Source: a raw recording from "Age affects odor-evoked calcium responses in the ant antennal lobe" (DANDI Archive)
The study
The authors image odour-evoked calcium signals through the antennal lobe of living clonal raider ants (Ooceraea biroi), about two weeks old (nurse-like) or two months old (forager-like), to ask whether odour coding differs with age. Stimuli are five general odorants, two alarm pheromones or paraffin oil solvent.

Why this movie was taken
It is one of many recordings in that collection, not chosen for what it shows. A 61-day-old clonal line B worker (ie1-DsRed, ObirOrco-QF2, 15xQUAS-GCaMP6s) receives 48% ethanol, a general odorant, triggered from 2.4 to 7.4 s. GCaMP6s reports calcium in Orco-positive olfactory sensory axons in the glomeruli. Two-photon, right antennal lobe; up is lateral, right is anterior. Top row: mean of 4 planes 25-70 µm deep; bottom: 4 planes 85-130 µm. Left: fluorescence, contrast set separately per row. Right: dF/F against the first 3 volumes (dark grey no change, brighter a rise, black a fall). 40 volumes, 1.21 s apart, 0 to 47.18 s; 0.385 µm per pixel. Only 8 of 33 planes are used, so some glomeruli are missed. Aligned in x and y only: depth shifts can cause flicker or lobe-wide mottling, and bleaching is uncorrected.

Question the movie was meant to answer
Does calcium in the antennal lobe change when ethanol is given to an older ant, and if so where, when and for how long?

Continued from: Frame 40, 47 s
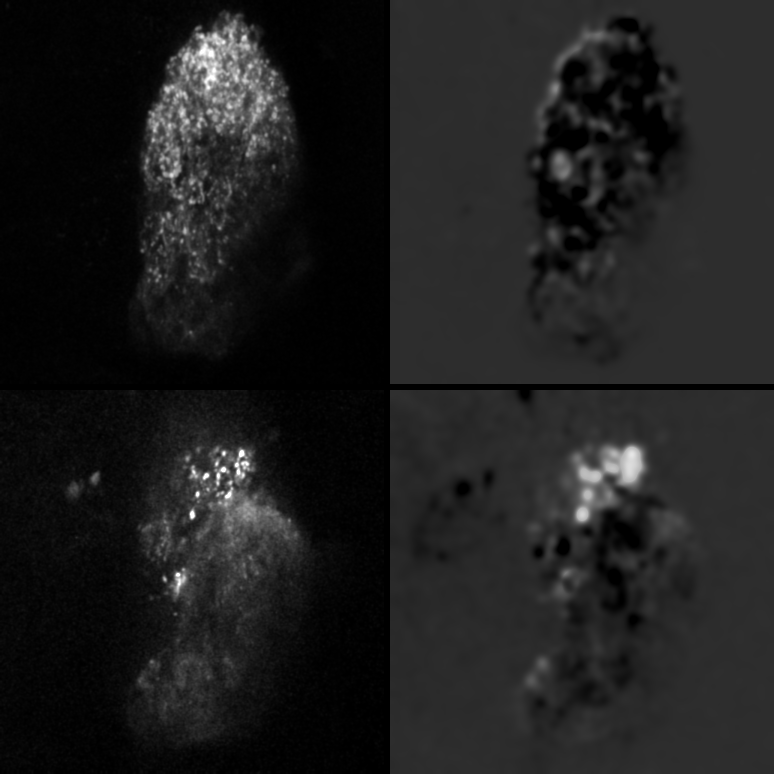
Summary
Orco-positive sensory neurons carry odour input from the antenna to the antennal lobe, where GCaMP6s reports calcium in their glomerular terminals. At 0 s the terminals rested densely packed in the superficial planes and sparser, with bright puncta, in the deep planes. At 5-6 s, during the ethanol pulse, axons at the lateral end of the deep lobe brightened, but lost most of that gain by 7 s. At 7-8 s a glomerulus-sized spot of lateral superficial terminals rose by about 13%, while the lobe as a whole did not, and then faded over several seconds. From 11 s movement dominated. The lateral deep axons brightened again at 11-15, 19, 28, 30, 36, 40, 42 and 47 s, the last being about the strongest. Extra puncta appeared or vanished with these changes, while the medial deep lobe often darkened as the lateral axons brightened. Superficial terminals broke into light and dark patches on a partly different schedule and dimmed by about 16% overall, as in this ant's other trials, which suggests bleaching. The tissue probably deformed unevenly in depth, perhaps through muscle or gut movement.

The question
Probably yes, but weakly. The best candidate is the lateral superficial rise: barely present at 5-6 s, about 13% at 7-8 s, still about 9-13% above the rest of the lobe at 10-13 s and about 5% by 15 s. The tissue shifted at 11 s, so the later part of that duration is uncertain. The same site rose by about 10% at the same time in this ant's repeat ethanol trial, and isopropanol evoked a larger response that includes it. Another older ant given ethanol also showed a lateral superficial rise, starting at about 5-6 s. The more obvious lateral deep rise at 5 s is probably movement: it collapses within one volume, recurs long after the pulse, hardly appears at 5 s in the repeat ethanol trial, and in the isopropanol trial the same place brightens at 2.4 s, too early for odour. The early gain in the posterior arc is also uncertain, because the repeat ethanol trial lacks it. No solvent trial was compared, and unsampled glomeruli may have responded.

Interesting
1. Lateral superficial terminals rise late in the pulse and outlast it by a few seconds. This could be weak, slow recruitment of one or a few glomeruli by ethanol, with GCaMP6s and lingering odour prolonging it (moderate confidence in calcium, low in duration). Solvent trials, several ethanol doses and full-stack tracking of that glomerulus would test it.

2. The lateral deep axons brighten repeatedly at irregular intervals, often opposite to the medial lobe. This probably reflects recurring brain deformation, though spontaneous sensory firing is possible (moderate to high confidence in movement). Recording a calcium-insensitive marker in the same axons, with full-stack depth registration and body movement monitored, would separate them.

3. A glomerulus-sized patch over the ring-like posterior outline in the superficial lobe is light at 4, 6, 11 and 28 s and from 39 s onward, but weak at 5, 7 and 35 s. Switching on and off between successive volumes fits one glomerulus displaced from its baseline position better than raised calcium (low confidence in calcium). Tracking it in three dimensions across solvent and ethanol trials would help.

4. Deep puncta at the lateral end and posterior side are far brighter than the surrounding neuropil. They could be axon bundles, swollen varicosities or autofluorescent deposits in an older ant (low confidence in any one). Spectral imaging of unlabelled siblings, and staining for GCaMP and synaptic proteins in young and old ants, would discriminate.

